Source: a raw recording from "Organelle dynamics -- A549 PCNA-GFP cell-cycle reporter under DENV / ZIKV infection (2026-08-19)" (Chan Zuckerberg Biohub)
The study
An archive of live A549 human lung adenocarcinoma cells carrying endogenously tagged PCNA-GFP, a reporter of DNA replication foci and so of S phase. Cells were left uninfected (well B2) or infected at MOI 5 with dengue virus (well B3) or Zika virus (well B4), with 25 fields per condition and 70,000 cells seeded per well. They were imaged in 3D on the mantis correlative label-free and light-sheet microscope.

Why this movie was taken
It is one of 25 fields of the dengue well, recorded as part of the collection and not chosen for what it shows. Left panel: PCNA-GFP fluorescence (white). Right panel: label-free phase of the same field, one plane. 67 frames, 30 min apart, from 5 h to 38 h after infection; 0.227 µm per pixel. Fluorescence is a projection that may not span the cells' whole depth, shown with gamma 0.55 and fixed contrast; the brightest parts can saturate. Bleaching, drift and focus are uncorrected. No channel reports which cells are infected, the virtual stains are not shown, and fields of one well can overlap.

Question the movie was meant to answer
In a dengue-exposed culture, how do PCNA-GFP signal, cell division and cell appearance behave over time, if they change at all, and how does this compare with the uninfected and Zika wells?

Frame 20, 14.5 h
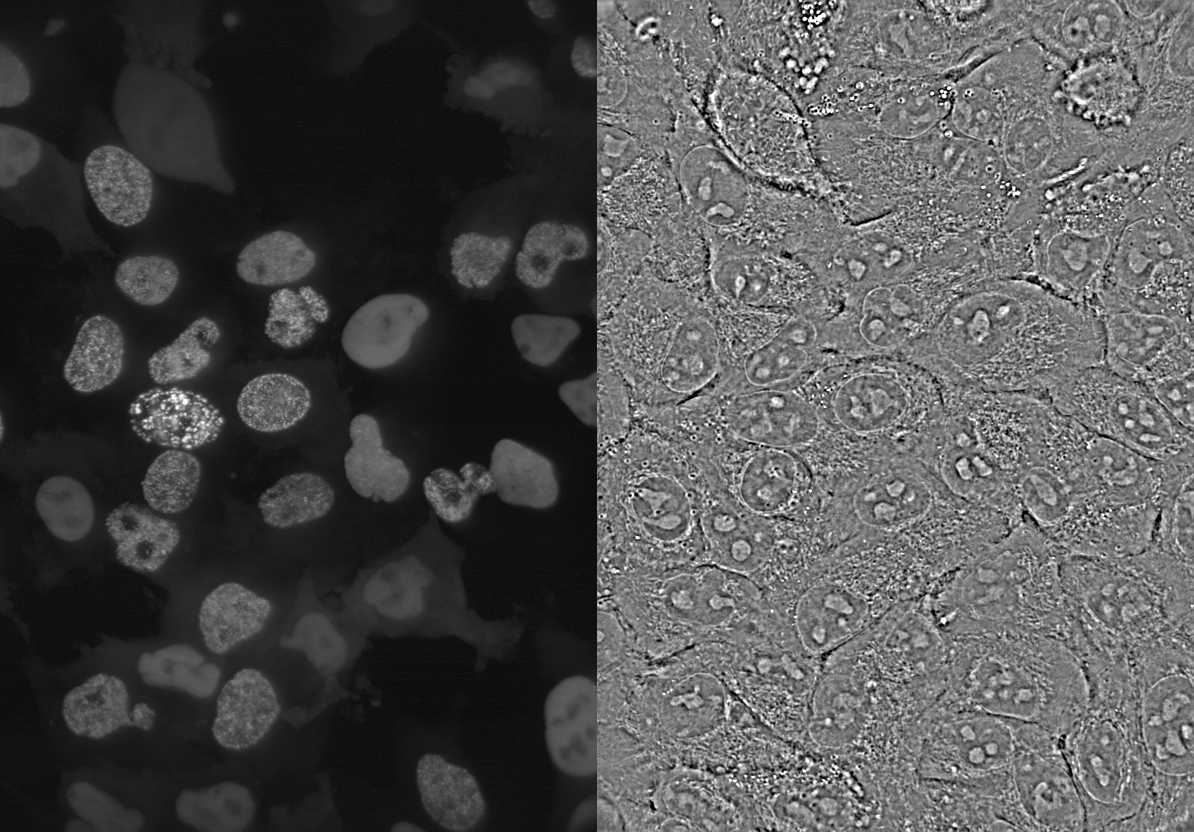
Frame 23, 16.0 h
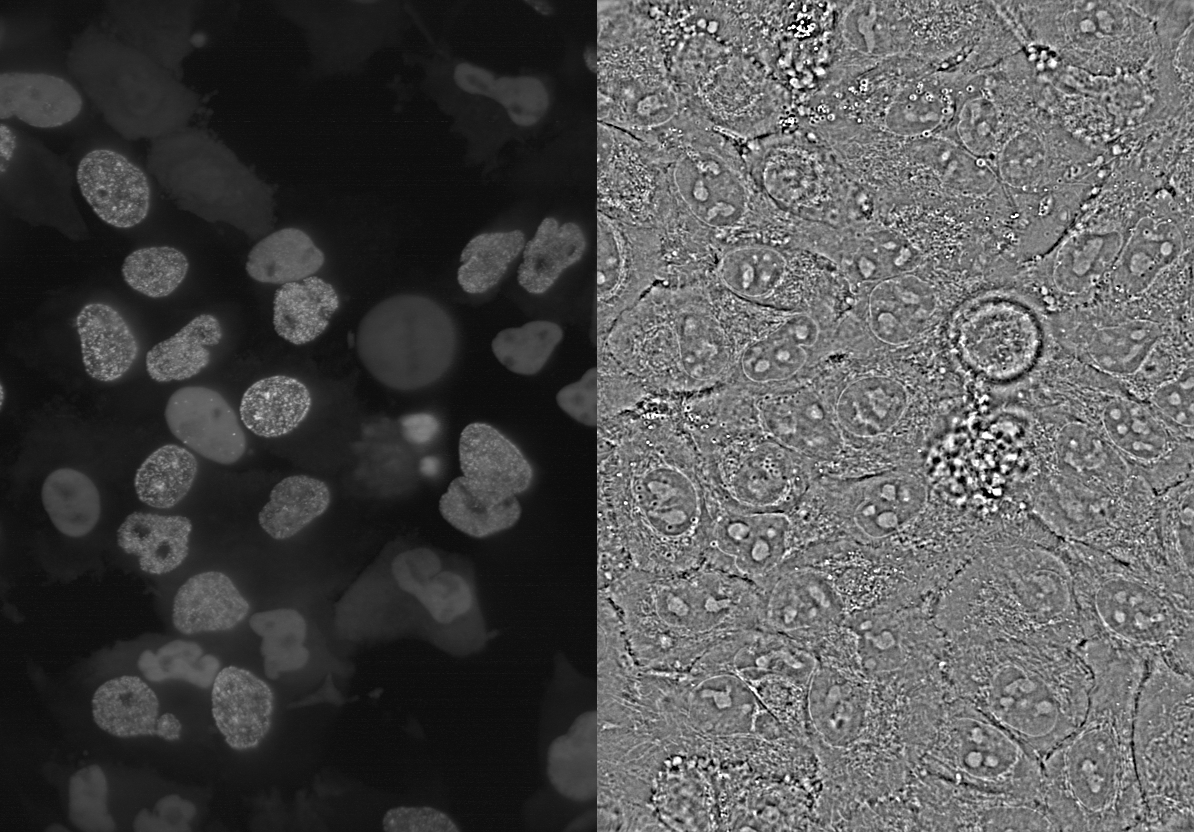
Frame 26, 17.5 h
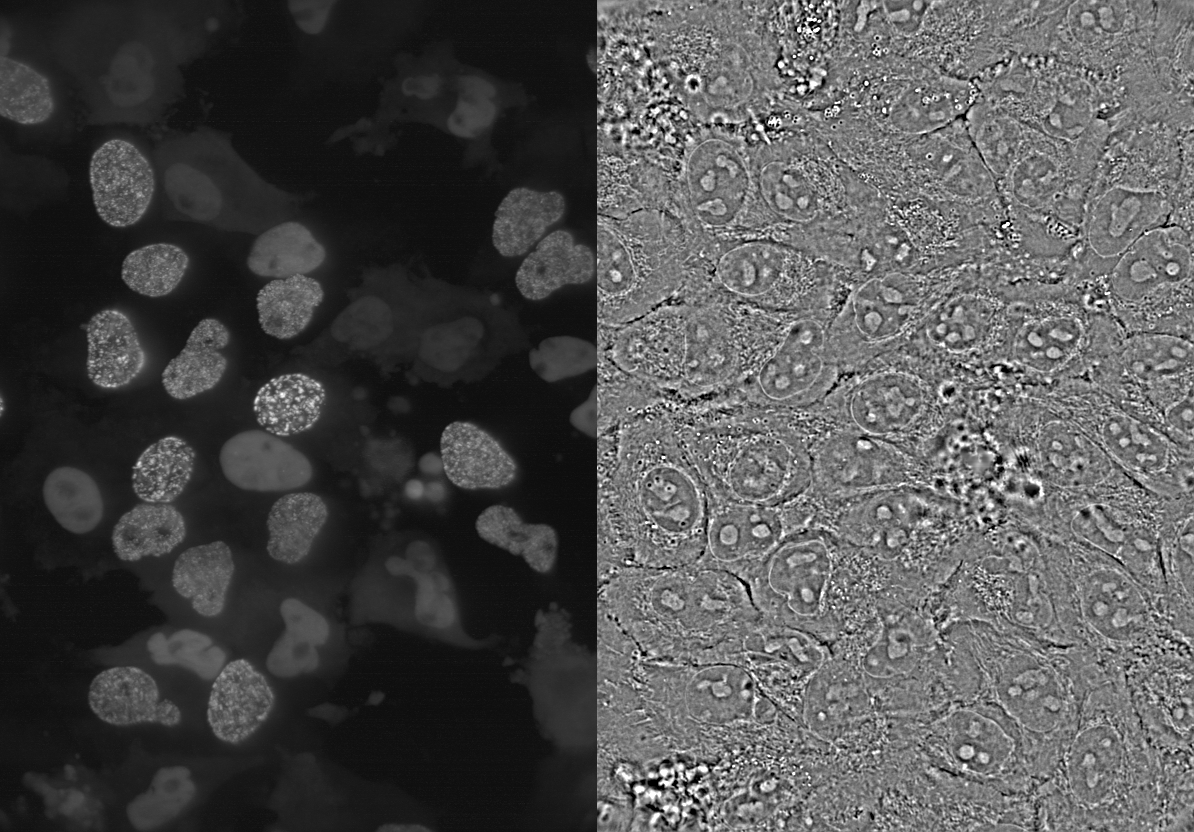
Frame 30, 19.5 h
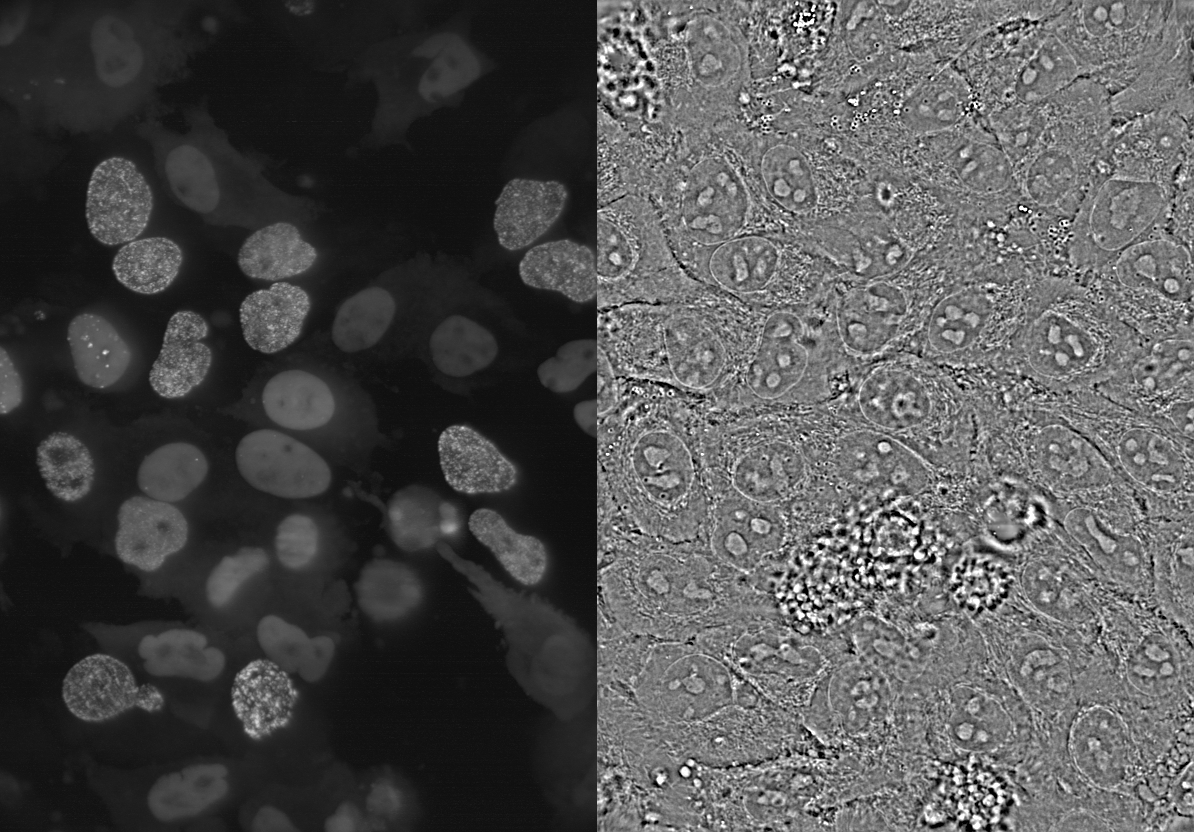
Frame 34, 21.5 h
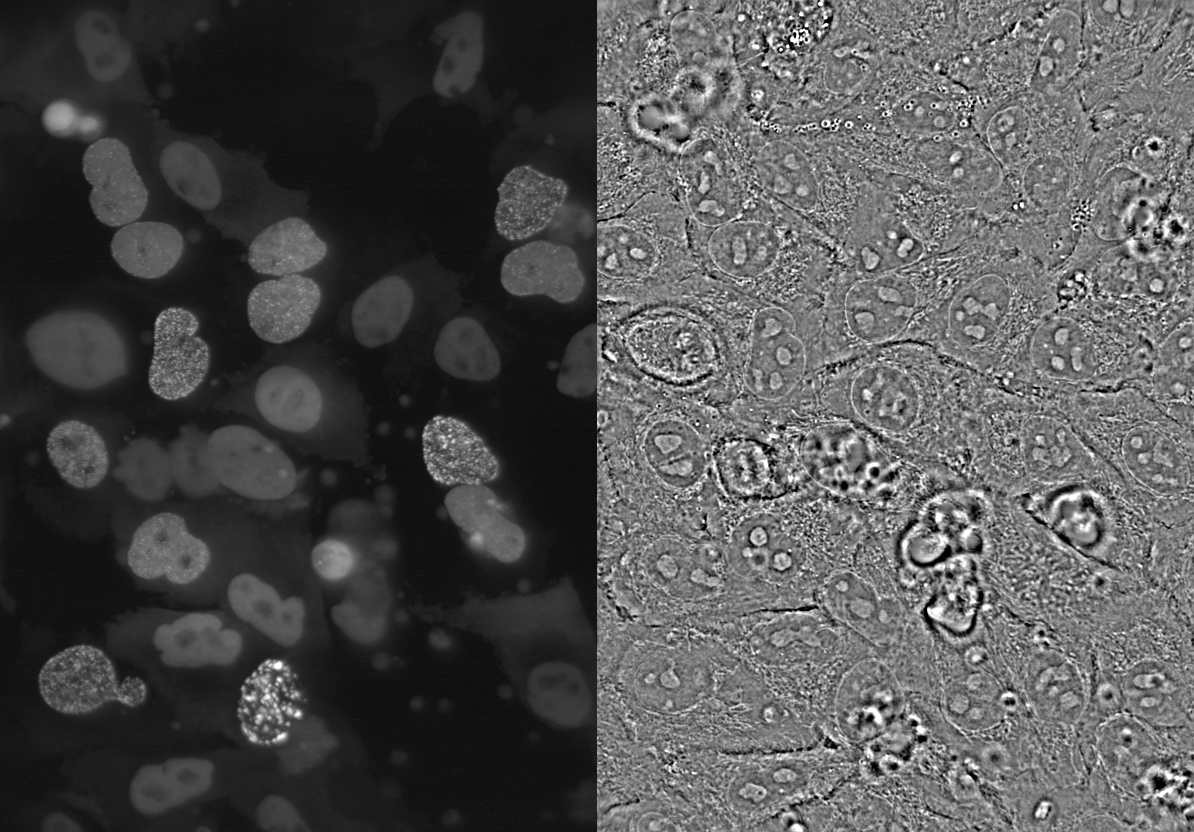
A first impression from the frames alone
Losing fine PCNA foci without passing through coarse late-S foci is often followed by apoptosis. Nuclei that reach large bright late-S foci mostly become smooth and divide. The pear-shaped nucleus, the pair and others fade from fine foci to a diffuse pool and later condense. Clamp unloading without the last replication stage suggests aborted or stalled replication, from a checkpoint, nucleotide shortage, shutdown of host protein synthesis or DNA damage. The earlier tally reported normal coarse exits in uninfected fields (6 of 6) and few here (2 of 8). The counter-example is the upper-left nucleus, which kept foci until just before it collapsed, so fading is not required for death.

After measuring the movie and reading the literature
Dengue-exposed cells lose DNA-copying spots midway
In two films from one dengue well, 19 cells lost the spots that mark DNA copying before reaching the usual last stage, a few regained them hours later, and none of the 13 followed closely divided (11 died), a pattern not found in the 29 completed copying phases measured in uninfected films; the cause was not tested.

Three things this report cannot show come first: whether DNA synthesis stopped (no EdU), whether the cells were infected (no marker), and why. Scoring was unblinded and covers one well per condition.

In uninfected A549 cells PCNA passes from bright early foci through a fine mid-S texture to large late foci, then becomes smooth. All 29 exits measured in three uninfected fields had the coarse stage; S with visible onset lasted a median 16 h (n=15).

In the main dengue field 12 nuclei exited that way and at least nine divided. Thirteen lost a fine pattern without a clear coarse stage, including the nuclei the first reader named as examples; one in each group is borderline. Their foci had lasted a median 8.25 h, partly expected from leaving early. None of the 13 divided and 11 died, eight within 4 h of the last loss, against none of 12 after coarse exit. A second dengue field had six early losses and four clear coarse exits. The crowded Zika field gave no identified case among about 26 exits, but contrast was lower there, 14 of 26 peaked below the uninfected minimum, and only about nine were viewed, so that contrast is provisional.

The first reader missed that loss can reverse: clearly in four nuclei, weakly in three. One right-hand nucleus was smooth for about 8 h before reloading. This argues against loss being only the first step of dying.

Could the images have produced it? Nucleoli stay sharp and neighbours keep foci. However, nuclear GFP fell in 16 of 20 dengue comparisons against 3 of 8 uninfected exits, and edge slope fell slightly in most nuclei of both groups. Some defocus, or real loss of PCNA, is therefore possible, and a projection that does not span the nucleus could hide late foci in some cells. The raw stacks are needed.

The cause is inference. In A549, DENV4 but not ZIKV arrests translation through PKR (PMC10653888), this stress response slows forks (PMC7366693), and hydroxyurea makes PCNA leave and rejoin forks (PMC11765805, a check, the nearest known behaviour). Nucleotide shortage, DNA damage and early death remain open.

The link to death is an association. Foci-positive nuclei, a nucleus never in S and a daughter of a normal exit also died.

No paper comes with the data, and ten searches found no report of PCNA focus loss or reloading in flavivirus infection. What is left as new is this behaviour in a dengue-exposed culture, with single-cell fate.

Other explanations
1. Nucleotide shortage or a damage checkpoint (ATR/Chk1), about 25%. For: low hydroxyurea removes mid/late PCNA patterns (PMC3447815); high hydroxyurea strips PCNA reversibly (PMC11765805). Against: no direct evidence here; untested.
2. First step of death (caspases, energy failure), about 20%. For: 8 of 13 dead within 4 h; nuclear GFP falls; the peanut nucleus drops to 0.56 of its signal and is dead about 1 h later. Against: delays up to 13 h, 2 survivors, 4 clear reloads.
3. Coarse stage missed because of 30-min sampling, video coding or a projection that does not span the nucleus, about 12%. For: the raw 3D data are not available; the crowded Zika field shows that contrast can fall to 0.20 in nuclei that do have coarse foci. Against: fine foci were resolved in the same nuclei just before; 29 of 29 uninfected exits show coarse foci in the same projection; none of the 13 divided.
4. Defocus or nuclear lifting, about 8%. For: edge slope and nuclear GFP usually fall. Against: sharp nucleoli, neighbours unaffected, edge slope also falls in uninfected exits.
5. Crowding or nutrient exhaustion, about 8%. The denser Zika field argues against it, provisionally; no uninfected field matches the density.
6. Background death: smooth nuclei (track 22), foci-positive nuclei (64, 124, D14 22 and 51) and a daughter of a coarse-exit cell also died. Loss is not required for death and not shown to cause it.
7. Well or light effect unrelated to virus: not excluded.
Rivals 1, 2 and the translation trigger concern cause and can overlap.

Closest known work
Nearest phenomenon: PMC11765805 (opened, passages), hydroxyurea causes rapid PCNA focus loss and reloading in the same live cell. Differs: drug, minutes, cells recover and divide.
PMC3447815 (opened, passages): low hydroxyurea abolishes mid and late endogenous PCNA patterns. Differs: S more than doubles in length and completes, cells divide.
PMC7366693 (opened, passages): integrated stress response stalls forks within 1 h. Differs: U2OS, chemical triggers, fibre assay; no virus or PCNA imaging in the passages read.
PMC10653888 (opened, passages): A549, DENV4 but not ZIKV arrests translation. Differs: no host DNA replication in the passages read.
PMC8177694 (opened, passages): RNase L active in many DENV2-infected A549 cells. Differs: no S-phase data in the passages read.
PMC9093132 (abstract only): Zika, DNA damage and unscheduled mitosis in neural progenitors.
PMC9937006 (abstract only): coronavirus polymerase and S arrest.
Left as new: loss, sometimes reversible, of replication foci in mid S in a dengue-exposed culture, followed in single cells to death without division.

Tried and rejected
- Automated 'exits' that were dying bodies (main 84, 136, 171 and late 9; D14 37) removed after viewing.
- Zika: tracks 10, 146 and 164 were mid-S dips, not exits; 30 and 1 show a dim coarse stage; 56 died with foci; edge track 197 excluded. Tracks 3, 9 and 27 drop to about 0.02 between two S phases, read as successive cycles but not followed in between, so reloading in Zika is not formally excluded.
- Uninfected dips: 80 is a coarse exit followed by a tracking switch, 14 a new cycle; 16 was read from its trace only.
- Raw-intensity overlap test uninformative; band-pass version found no shared region.
- First edge script returned nan; redone.
- I first set aside the GFP totals as too variable; on rechecking they fall in 16 of 20 dengue comparisons and are now reported as counter-evidence.
- 'Seven reloads' was narrowed to 4 clear and 3 weaker.
- Scoring by one observer, unblinded; tests treat cells as independent.
- No call remained to view every Zika exit or to open another movie.

